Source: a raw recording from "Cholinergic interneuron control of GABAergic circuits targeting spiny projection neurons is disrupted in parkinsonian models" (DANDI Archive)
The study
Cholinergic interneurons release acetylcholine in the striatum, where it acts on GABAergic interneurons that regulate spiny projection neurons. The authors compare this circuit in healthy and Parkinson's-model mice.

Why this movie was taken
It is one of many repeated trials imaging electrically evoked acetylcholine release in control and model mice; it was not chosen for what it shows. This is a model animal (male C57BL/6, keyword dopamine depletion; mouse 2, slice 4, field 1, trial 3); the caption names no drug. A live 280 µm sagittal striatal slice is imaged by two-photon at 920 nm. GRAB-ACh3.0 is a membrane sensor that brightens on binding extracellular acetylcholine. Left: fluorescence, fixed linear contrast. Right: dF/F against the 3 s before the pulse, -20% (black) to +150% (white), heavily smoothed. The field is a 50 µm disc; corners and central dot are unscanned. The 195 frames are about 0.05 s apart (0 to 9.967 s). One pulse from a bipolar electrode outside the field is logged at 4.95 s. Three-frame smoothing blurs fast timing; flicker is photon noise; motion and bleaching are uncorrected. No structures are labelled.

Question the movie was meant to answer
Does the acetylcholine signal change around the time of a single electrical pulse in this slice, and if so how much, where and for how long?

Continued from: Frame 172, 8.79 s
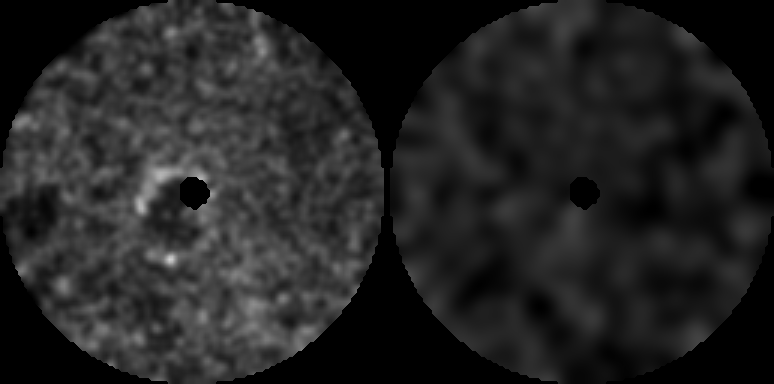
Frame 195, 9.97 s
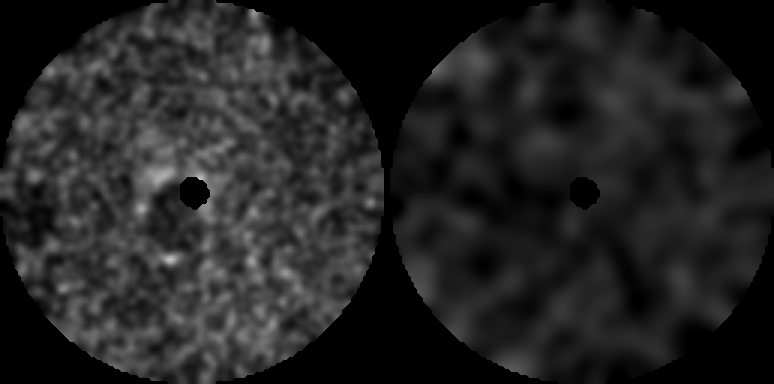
The slice ends the recording at rest, with no second synchronous release of acetylcholine in the 5 s after the pulse. GRAB-ACh3.0 averages close to its pre-pulse level, and its faint patches keep changing place. One near the upper-left edge is brighter at 9.97 s, but the movie ends before its persistence can be tested, and the last frame is grainier, so noise is likelier than local release. The central cell body keeps its dim interior, partial rim and neighbouring bright point.

A single shock thus evoked one field-wide transient: roughly a doubling of fluorescence within about 0.1 s, half lost by about 0.3 s, and near baseline by about 1.3 s. Synchronous release from many cholinergic varicosities, then hydrolysis and diffusion, explains this best. The terminals clearly retain releasable acetylcholine in this dopamine-depleted mouse, but whether release or clearance is altered needs control slices and repeated trials.

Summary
Cholinergic interneurons supply this striatal neuropil through dense axonal arbors. Acetylcholinesterase and diffusion clear what they release, and GRAB-ACh3.0 reports the balance at cell membranes. Through 4.83 s the slice was at rest, with only shifting noise; asynchronous tonic release could have continued unseen. The signal first rose at 4.88-4.93 s in the central neuropil and occupied nearly the whole field by 4.98-5.03 s, nearly doubling fluorescence. Such broad, steep onset fits one shock exciting many cholinergic axons together, though the movie does not show which fibres were driven. Decline was clear by 5.14 s. The signal had lost about half its peak by 5.29 s, stood at 10-25% above baseline at 5.60 s, and was near rest by 6.2 s. No second synchronous release followed through 9.97 s. Two probable cell bodies stayed dim inside, as expected if the sensor sits on surface membrane. The central cell's bright rim gained only about 40%, so much of its glow is probably internal sensor or autofluorescence.

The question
Yes, the acetylcholine signal changes around the pulse, and the movie answers clearly for this trial. GRAB-ACh3.0 rises to about 80-105% above baseline across most of the neuropil (mean about 90%; 4.98-5.03 s), locally near 130%, but only 20-40% inside the central cell body. It halves by about 0.3 s after the pulse (5.29 s), decays with a time constant of about 0.32 s, and returns near baseline by about 1.3 s (6.22 s), staying there to 9.97 s. Exact latency is only partly answered: smoothing places the onset slightly before the logged pulse, which falls within the sweep at 4.93 s. The final return is uncertain within noise and drift. One trial cannot show an effect of dopamine depletion: single trials in two control fields peaked near 94% and 16%, and in three other model fields near 52-120%.

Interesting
1. Some neuropil responded more than its neighbours. The band above the centre stayed 15-25 points higher from the peak to about 5.60 s, and a strip beside the central cell body was the weakest. This could mean uneven release or uneven sensor. Confidence is moderate that the pattern is real, low for the cause. The centre's earlier onset is not evidence, since control and other model fields show the same order, as scan timing would produce. Averaging trials in this field and a saturating acetylcholine puff would separate release from sensor.

2. The decay follows a single exponential well, suggesting clearance in proportion to the remaining acetylcholine. In other slice work, a drug that inhibits acetylcholinesterase prolongs this sensor's signal (PMC13449880), while a model gives diffusion the larger part in shaping acetylcholine's spread (PMC8878708). Confidence is moderate for the pattern but low for the mechanism, because sensor unbinding contributes. The time constant was about 0.24 s in two control fields and 0.26-0.32 s in four model fields including this one, too few to call a difference. Partial enzyme inhibition and calibrated puffs would help.

3. Neither a rebound nor a sustained undershoot followed the transient. Interneurons may have resumed firing asynchronously, or paused without visibly lowering a small resting signal. Confidence is moderate that no large synchronous rebound occurred, but a pause remains untested. Cell-attached recording during imaging, with muscarinic block to reveal the sensor's resting occupancy, would help; the GRAB sensor is itself muscarinic-based, so the blocker must be interpreted accordingly.

